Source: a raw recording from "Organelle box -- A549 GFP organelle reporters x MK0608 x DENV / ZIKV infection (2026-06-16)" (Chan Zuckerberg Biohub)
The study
Live human lung adenocarcinoma cells (A549), each well carrying one GFP organelle marker and one mCherry virus reporter, are filmed with or without dengue or Zika virus, and with the antiviral MK-0608 (blocks viral genome replication) or its solvent DMSO.

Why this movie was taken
It is one of 16 fields of well C1, dengue virus plus DMSO; uninfected and drug-treated wells are the comparisons. Nobody chose it for what it shows. Top left: GFP-SEC61B, marking the endoplasmic reticulum (maximum projection, perhaps not the cells' whole depth). Top right: label-free phase, one plane. Bottom left: mCherry pAL40, a dengue infection sensor; from general knowledge, not the record, such sensors are anchored in the endoplasmic reticulum and move to the nucleus when the viral protease cuts them. Bottom right: merge, GFP green, mCherry magenta. Spinning-disk confocal, 0.353 µm per pixel. Only 4 frames, at 0, 6, 12 and 18 h after the first; filming began a few hours after virus was added, dose not given. Cells may move, divide or detach unseen between frames. Fluorescence is shown with fixed contrast and gamma 0.7; the brightest parts can saturate. No bleaching, drift or focus correction.

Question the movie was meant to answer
Do the distribution of the endoplasmic reticulum marker, the location of the sensor signal, or the cells' shape and number change over 18 h in this virus-exposed well, and if so in which cells and when?

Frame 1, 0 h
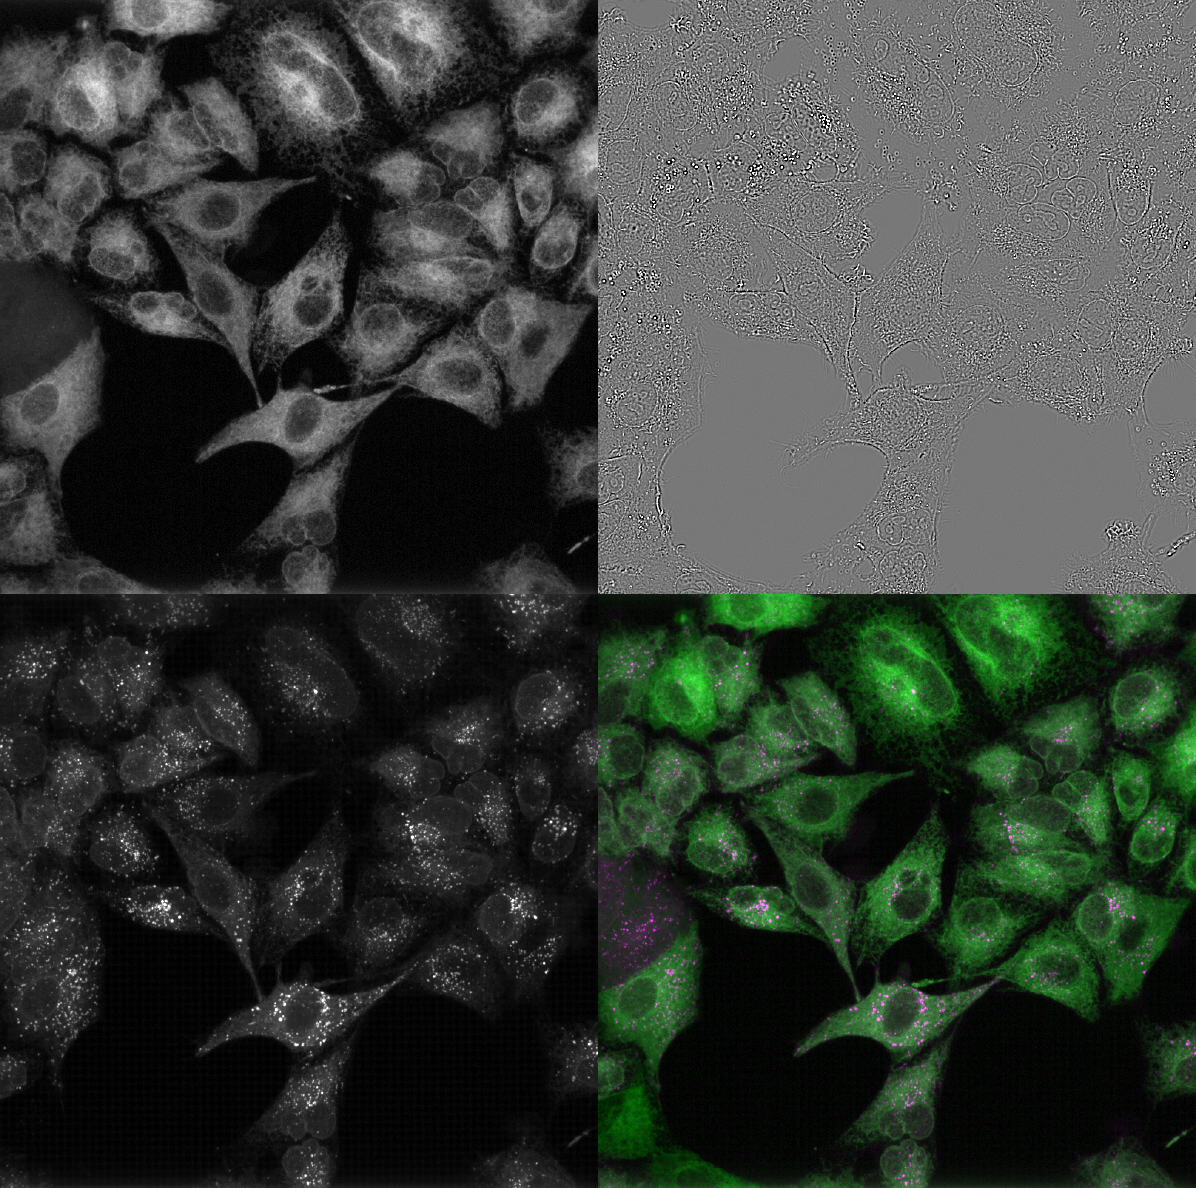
These A549 cells offer dengue virus the organelle it depends on, the endoplasmic reticulum (ER). SEC61B, a subunit of the channel that feeds new proteins into the ER, outlines a continuous membrane system: dense sheets around the nucleus, a lacy network toward the thin cell edges, and the nuclear envelope as a rim. From other work, dengue RNA is translated at this membrane into one polyprotein, cut partly by the viral NS2B-NS3 protease, and the genome is copied in pockets of ER membrane. The sensor should report that protease by releasing mCherry into the nucleus. DMSO leaves replication unblocked.

At this point the cells give no clear sign of protease activity. The sensor lies in a faint ER and nuclear-rim haze and in many cytoplasmic puncta, often clustered beside the nucleus, while nuclear interiors stay dim. The puncta are probably mCherry accumulating in lysosomes, or sensor aggregates, rather than viral structures. Infection may still be too early to detect. Most cells are spread and attached, some spindle-shaped beside open gaps. Cells already differ: one at the edge carries puncta with almost no SEC61B, two large cells have intense perinuclear ER, and several have lobed or multiple nuclei. Such starting variation cannot be credited to virus.

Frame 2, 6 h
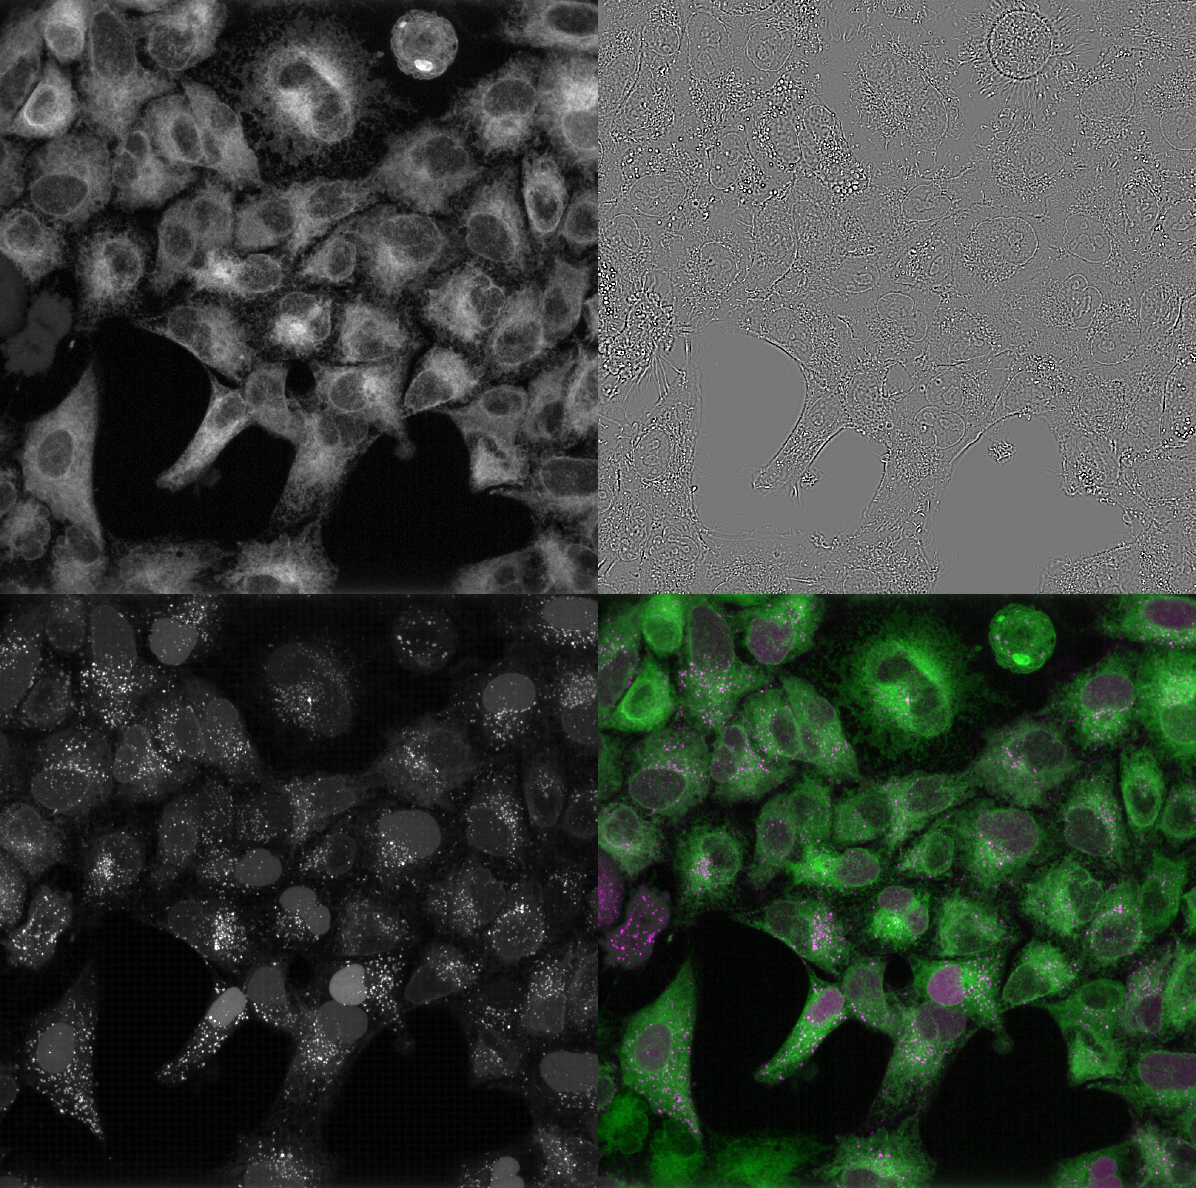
A subset of cells now probably contains active dengue protease. The sensor fills a dozen or so nuclei that would have been dim at 0 h, most strongly in two cells beside the lower gaps, while neighbours keep dark nuclei. That fits cleavage freeing mCherry from the ER for nuclear import, and implies that viral polyprotein is being made there; a similar ER-anchored sensor began entering nuclei about 8 h after dengue infection (PMC9640912). The uneven response probably reflects different entry times or replication rates. Uninfected fields show no comparable filling, which argues against protease-independent leakage. Puncta persist in sensor-carrying cells, but a few cells at the lower edge have SEC61B and no detectable sensor, so they cannot report infection.

The ER remains a network in most cells. Two sensor-positive cells near the centre hold a dense SEC61B patch against the nucleus, perhaps early virus-driven membrane gathering, but other positive cells lack one, and the large cell with intense ER still has a dim nucleus.

Cells have moved and filled part of the central gap, and some are still dividing. A rounded cell with SEC61B clumps and retraction fibres sits near where a large cell had spread; its sensor puncta avoid a central zone and no nucleus stands out, so mitosis is the likeliest reading. At the edge, an SEC61B-poor cell is pinched at the waist and blebbing, with a dark slit in each half, and is probably finishing division.

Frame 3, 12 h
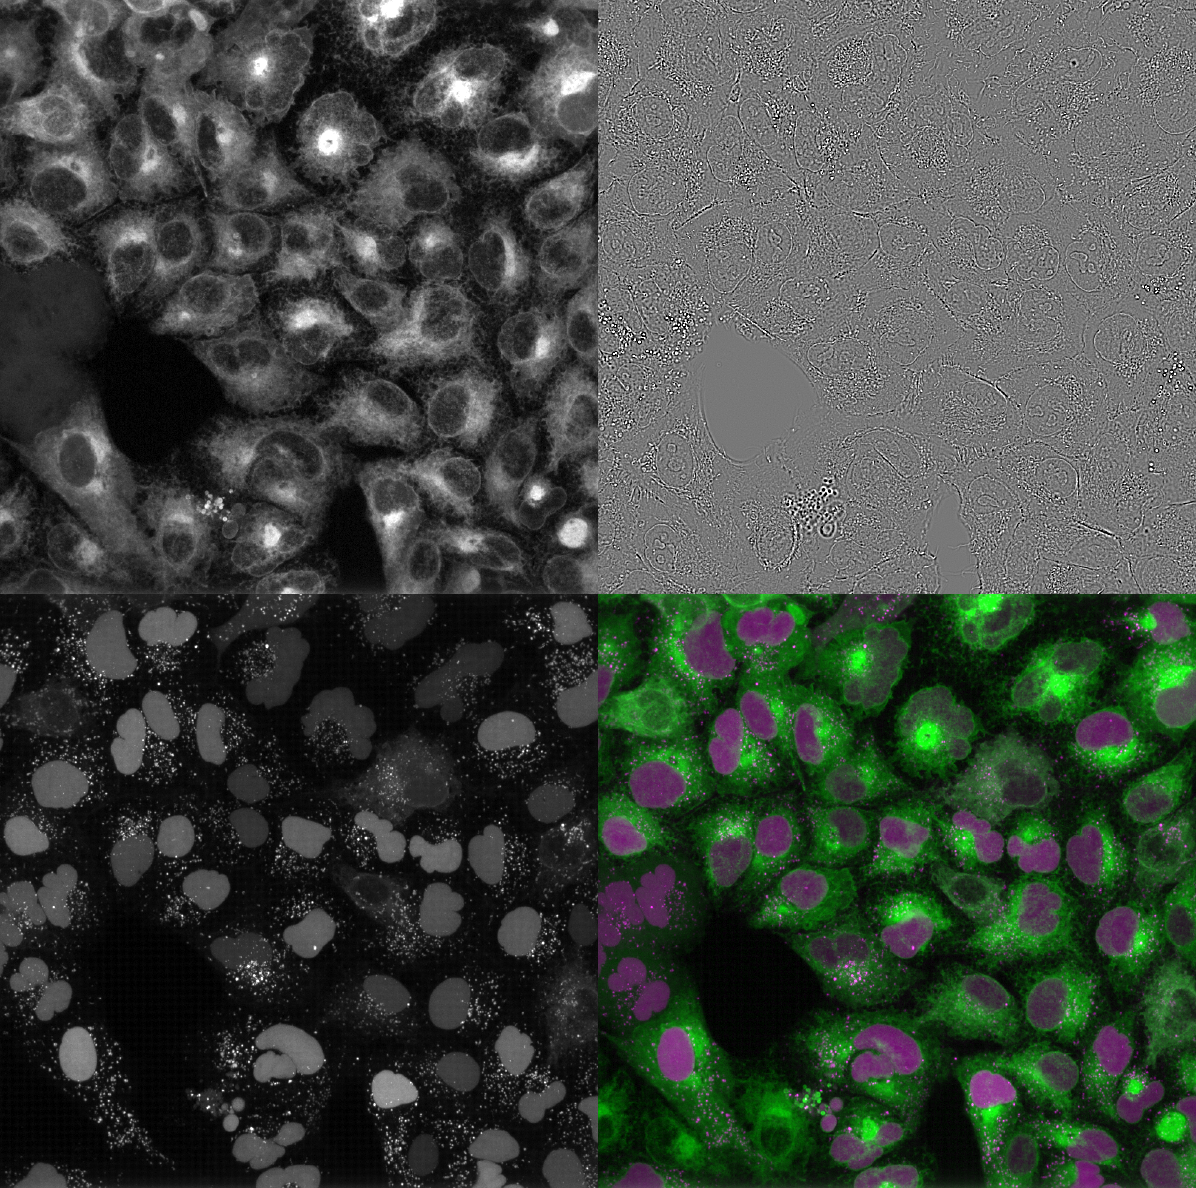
Dengue protease activity has probably spread from a minority to most of the cells: the sensor now fills most nuclei, often more strongly than at 6 h. The SEC61B-poor cells at the edge respond too, so the shift does not require high marker expression. A few cells that carry the sensor still have dark nuclei and an even ER network, and may be uninfected or at an earlier stage.

The ER itself is now reorganising. Many cells gather SEC61B into a dense patch beside the nucleus, and nuclei bend or lobe around it; the brightest patches cover about three times the area they did at 6 h, and uninfected fields show no such rise. This strengthens the earlier idea of virus-driven membrane gathering. In other flavivirus work ER clusters converge beside the nucleus (PMC10754076), and in A549 cells with West Nile or Zika virus replication membranes collect at the microtubule-organising centre (PMC13288479); the two studies disagree on whether microtubules are needed. Patch and sensor do not scale together: some of the most compact patches sit beside only moderately filled nuclei, and lobed nuclei already existed at 0 h. Two cells at the lower edge that carry no detectable sensor also gather SEC61B, so a dark nucleus there cannot be read as lack of infection.

Cells have spread into much of the gap. A blebbed cluster with sensor-filled fragments suggests one death, but there is no widespread loss; infection is not proven as its cause.

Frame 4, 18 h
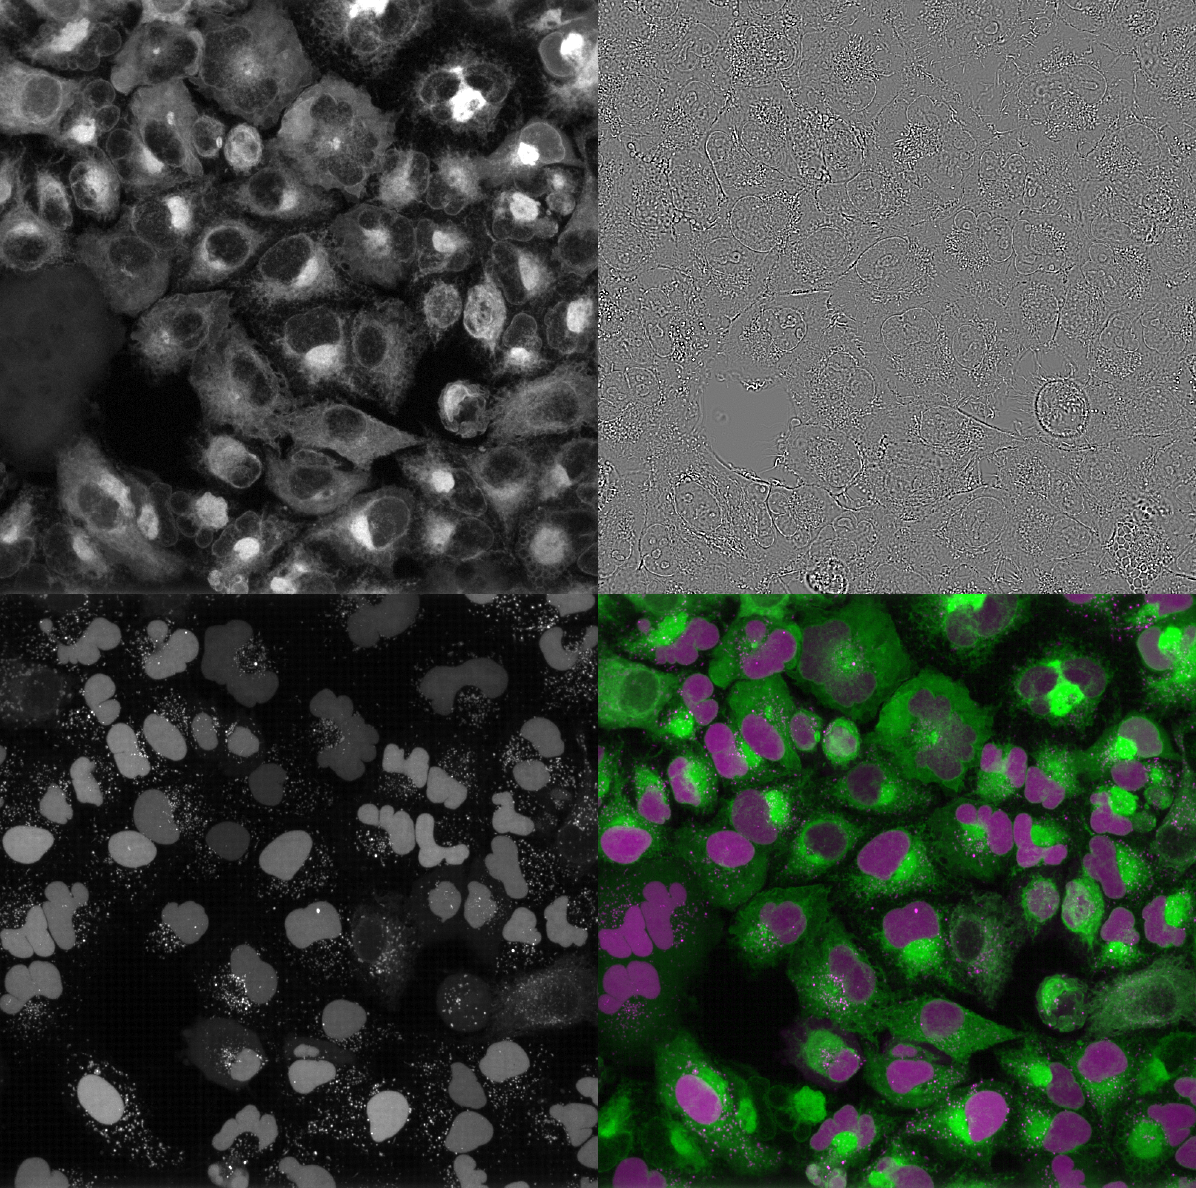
The ER is now condensing further in many cells. SEC61B has gone from diffuse perinuclear brightening to compact, sharp-edged masses that press into sensor-filled nuclei, many of them kidney-shaped or lobed. Few further nuclei switch on, but those already filled keep gaining sensor, by about a fifth in most nuclei that can be matched to 12 h, so cleavage probably continues. The masses probably reflect viral remodelling and clustering of ER membrane, though SEC61B alone cannot show replication sites. The few cells that carry sensor haze around a dark nucleus keep an even, lacy ER, which strengthens the link to infection. Cells at the lower edge with no detectable sensor do hold compact masses; they are blind to the protease and are no exception to that link.

The link is not strict: some sensor-positive cells still have a spread network, and two large cells with lobed nuclei, apparently those with bright patches at 12 h, have spread and largely lost them. Condensation may therefore reverse, or depend partly on cell shape.

Several cells have become compact or rounded. One, beside a new gap, is probably in mitosis: it has retraction fibres, its SEC61B forms a crescent round a clear zone without a nuclear rim, and faint sensor fills the whole cell, as expected if cleaved mCherry leaves a dissolved nucleus. A blebbed body with sensor-filled fragments at the lower edge suggests a death, and another cell is packed with clear vacuoles outlined by SEC61B, perhaps under stress. Most cells remain attached, so widespread killing is not evident by 18 h.

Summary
Dengue virus makes its proteins at the ER as one polyprotein, cut partly by the viral protease, and copies its genome in remodelled ER pockets (from other work). The sensor, if built as assumed, turns that protease's activity into mCherry moving from ER to nucleus, as a similar published sensor does (PMC9640912). At 0 h nearly all nuclei are dim, the sensor lies in ER haze and puncta, and SEC61B shows mostly spread networks. By 6 h a dozen or so nuclei have filled, so protease is probably active in a subset. By 12 h most nuclei have filled, and many cells gather SEC61B beside the nucleus. By 18 h few further nuclei fill, but filled ones gain about a fifth more sensor, while the gatherings become compact masses in many cells, often set into bent or lobed nuclei. Protease activity thus appears to come before most ER condensation, as expected if accumulating viral proteins drive it. Some cells round, at least some of them probably to divide, and one or two appear to fragment, but most stay attached.

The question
All three features change. Sensor relocation is clearest: a minority of nuclei at 6 h, most at 12 and 18 h, with a few still dark. ER redistribution is clear at 12 h and stronger at 18 h, mainly in sensor-positive cells, though not all; a few cells at the lower edge carry no detectable sensor yet also condense their ER, so their infection state is unknown. Shape and number are less certain: cells fill the gaps while some become compact or rounded, but gaps fill equally in uninfected fields. Division, migration and death cannot be separated across 6 h intervals.

Control fields support attribution to infection. Uninfected cells, with DMSO or MK-0608, show neither field-wide nuclear filling nor a rise in ER masses over 18 h, and a second field of this well repeats the sequence. In one dengue field with MK-0608, most nuclei fill weakly and only by 18 h, while the ER stays spread. The drug probably delays protease build-up, and ER condensation seems to need more viral replication or protein than sensor cleavage does. With one or two fields per condition, this remains provisional.

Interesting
1. Cells with filled nuclei at 12 and 18 h have lost most ER haze, while dark-nucleus cells that carry the sensor keep it. Typical sensor haze over ER-rich areas falls by about a third here but rises in uninfected fields, and total sensor signal grows similarly in both. This suggests cleavage of an existing pool rather than greater sensor synthesis (fairly confident). Puncta persist, perhaps protected in lysosomes. Test: blot for cleaved sensor, mutate its cleavage site and co-stain LAMP1.

2. ER masses sit in nuclear notches. Membrane gathered around the centrosome could deform the nucleus, but lobed nuclei existed at 0 h and strongly lobed ones are about as common at 12 as at 18 h, roughly a fifth to a quarter of filled nuclei (low confidence). The mass may instead settle into existing notches. Microtubules are reported as needed for such clustering in West Nile-infected A549 cells (PMC13288479) but not for the movement of Zika compartments (PMC10754076). Test: image microtubules, centrosomes and lamin with dengue double-stranded RNA and NS3, with and without nocodazole.

3. Two large cells with lobed nuclei and modest sensor signal appear to lose their patches between 12 and 18 h, whereas other cells condense theirs. Condensation may be reversible or depend on cell spreading (low confidence, because identities are inferred). Test: track cells every 10–15 minutes, then stain the same cells for viral RNA.

